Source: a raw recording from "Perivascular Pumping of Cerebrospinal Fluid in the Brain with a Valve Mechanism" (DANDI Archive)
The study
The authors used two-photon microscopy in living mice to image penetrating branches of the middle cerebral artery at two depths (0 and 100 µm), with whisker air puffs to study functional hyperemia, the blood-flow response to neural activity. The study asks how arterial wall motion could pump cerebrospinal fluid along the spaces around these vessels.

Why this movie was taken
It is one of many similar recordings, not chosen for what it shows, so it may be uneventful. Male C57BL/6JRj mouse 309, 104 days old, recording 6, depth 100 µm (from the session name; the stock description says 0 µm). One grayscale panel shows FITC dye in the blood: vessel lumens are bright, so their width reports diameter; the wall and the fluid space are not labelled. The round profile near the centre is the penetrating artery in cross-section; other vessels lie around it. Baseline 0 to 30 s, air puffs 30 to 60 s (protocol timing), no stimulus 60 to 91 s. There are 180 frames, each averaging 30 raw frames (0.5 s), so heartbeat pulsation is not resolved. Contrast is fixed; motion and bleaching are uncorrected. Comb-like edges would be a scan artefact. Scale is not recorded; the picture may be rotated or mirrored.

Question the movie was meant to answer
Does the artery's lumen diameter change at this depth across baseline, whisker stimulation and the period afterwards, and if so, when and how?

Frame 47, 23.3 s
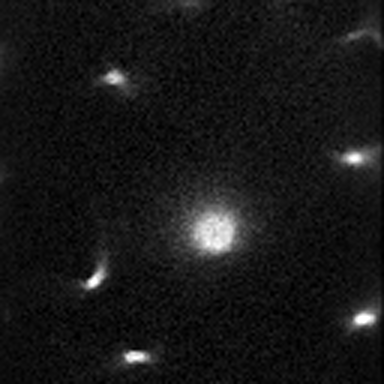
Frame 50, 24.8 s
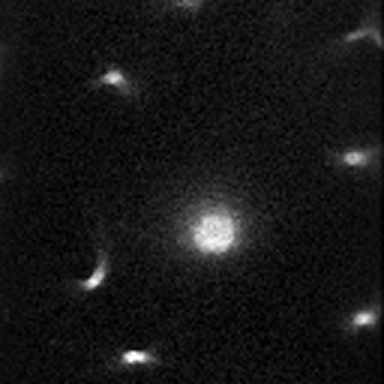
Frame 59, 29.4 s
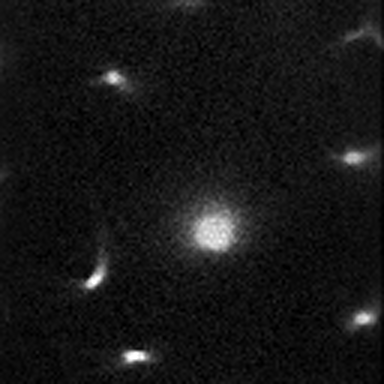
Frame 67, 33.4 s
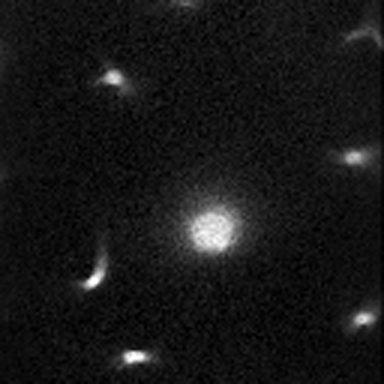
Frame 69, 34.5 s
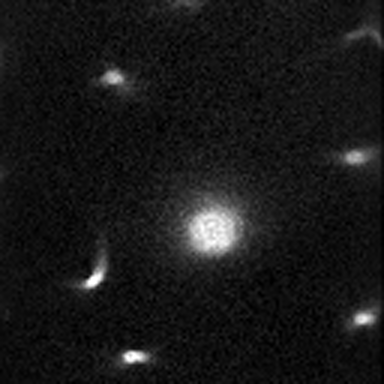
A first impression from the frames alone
The artery opens in 1.5-3 s but closes over several seconds, in spontaneous and puff-period dilations alike. Seen: the spontaneous dilation near 23 s (about 10%) and the peaks at 35.5 and 52.7 s share a fast rise and slow fall; the large ones need about 3-4 s to give back half. Inference: a common waveform across sizes and triggers suggests that muscle and wall mechanics set the time course, with the drive setting mainly the amplitude. The wall would push on perivascular fluid faster than it draws it back, which matters for pumping, although net flow cannot be seen.

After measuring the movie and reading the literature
Brain arteries open fast and close slowly
In recordings from four mice, an artery entering the brain nearly always widened within about one to three seconds and narrowed back more slowly, a lopsided time course already described in print together with its modelled effect on fluid flow.

What could not be tested comes first: the movies show only the blood-filled lumen, with no record of nerve activity, muscle calcium, movement or perivascular fluid. They can show the time course of the artery, not its cause or its effect on fluid.

The described time course is real. The artery of mouse 309 widens from -6.6% to +5.7% in two seconds before puffs are due, and later reaches +19% and +17%, each time closing more gradually. Rises take 1.1-1.5 s and falls 4.3-5.6 s (20-80%). Across six movies of four mice, fall exceeds rise in 25 of 25 detected dilations, or 22 to 25 of 25 when the window and drift correction are varied. All exceptions are small non-puff events (10-13 of 13); the puff window gives 12 of 12 throughout. An earlier, unequal-window detector gave two exceptions.

Half-second averaging does not create this: symmetric test pulses stay symmetric, and phase-randomised traces give 50%. Averaging does mean rises are upper limits. Some movies show motion correlated with diameter, but shifts are small and the measure is position-independent.

The interpretation is only partly supported. In 19 clear events peak opening and closing speeds scale with amplitude, and pooled puff and non-puff events do not differ detectably. That suits one response scaled by drive, but would look the same whether the wall or the signal sets the times. Against a fixed return, the two large dilations in the main movie keep 31% and 49% after five seconds. Published optogenetic constriction begins within 0.3 s, so slow closing is not an absolute limit of the muscle. The preferred account, inferred and about 65% likely, is fast signal-driven relaxation followed by waning signal and recovering tone.

A possible twist, slower closing outside the puff window, holds for 5 events in one artery (permutation p=0.10) and does not hold in the other movies. It is not claimed.

The finding is not new. PMC9107702 describes rapid dilation and slow return in functional hyperemia, models closing at about half the opening speed and derives net fluid flow from that asymmetry. What remains is a count of events in this dataset, including non-puff ones. The source paper, PMC10509587, could not be opened.

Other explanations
1. Muscle and wall mechanics set both times (first reader): for, amplitude scaling and no pooled puff/non-puff difference; against, variable closing within a vessel and published optogenetic constriction with 266 ms onset and 25% of peak at 0.6 s, which shows fast contraction is possible but not what ordinary closing is limited by. About 15% as sole cause.
2. The drive itself is lopsided: adaptation to puffs, arousal or movement bursts. For, diameter returns to baseline while puffs are due and dilates again; variable closing. Against, most non-puff events are also lopsided (10-13 of 13), though their trigger is unknown. About 20%; overlaps with the preferred account.
3. Averaging, peak picking, drift or display: rejected; detrending removes at most 3 of 25.
4. Motion or focus: unlikely in the main movie; correlations in some other movies are not fully separated from real tissue displacement.
5. 'Spontaneous' means only outside the protocol puff window; puff delivery and movement were not recorded.

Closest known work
Nearest: PMC9107702 (opened, passages), 2022. It says functional hyperemia usually consists of rapid dilation, peaking within two seconds, then a slower return over several seconds, citing earlier work; models peak closing speed at roughly half the opening speed; finds that asymmetry drives net radial flow into tissue; uses the same waveform for sleep dilations. Same: waveform, roughly twofold speed ratio, fluid implication. Left as new: only the per-event counts in this dataset, including non-puff events.
PMC7441569 (opened, passages): gamma-function arteriole response to locomotion and perivascular flow; no decay comparison seen.
PMC9481242 (opened, passages): fast optogenetic constriction of penetrating arterioles; bears on mechanism.
PMC7556878 (opened, passages): spontaneous arteriole fluctuations persist under muscimol; no waveform comparison seen.
PMC12567072 (opened, passages): endfoot valve model citing Gan 2023.
PMC9941497 (opened, passages): sleep vasomotion and modelled flow; no asymmetry statement in passages searched.

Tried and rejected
Exponential decay fits: time constants from 2.8 to 60 s, many with errors as large as the value, so not used. First detector had unequal search windows and gave 2 ratios below 1; replaced by symmetric windows, time reversal, window/detrending variation and surrogates. Amplitude against rise (rho 0.37, p=0.07) and fall (rho 0.16, p=0.45): no clear dependence, but the rise trend is not excluded. Velocity skew is positive over every whole movie, but in the baseline alone it is near zero or negative in mice 310, 312 and 314 (0.38, 0.11, -0.26), where few spontaneous dilations occur, and -0.11 after puffs in mouse 310. Context-dependent closing: not supported across movies. Fluid movement and heartbeat: not measurable.

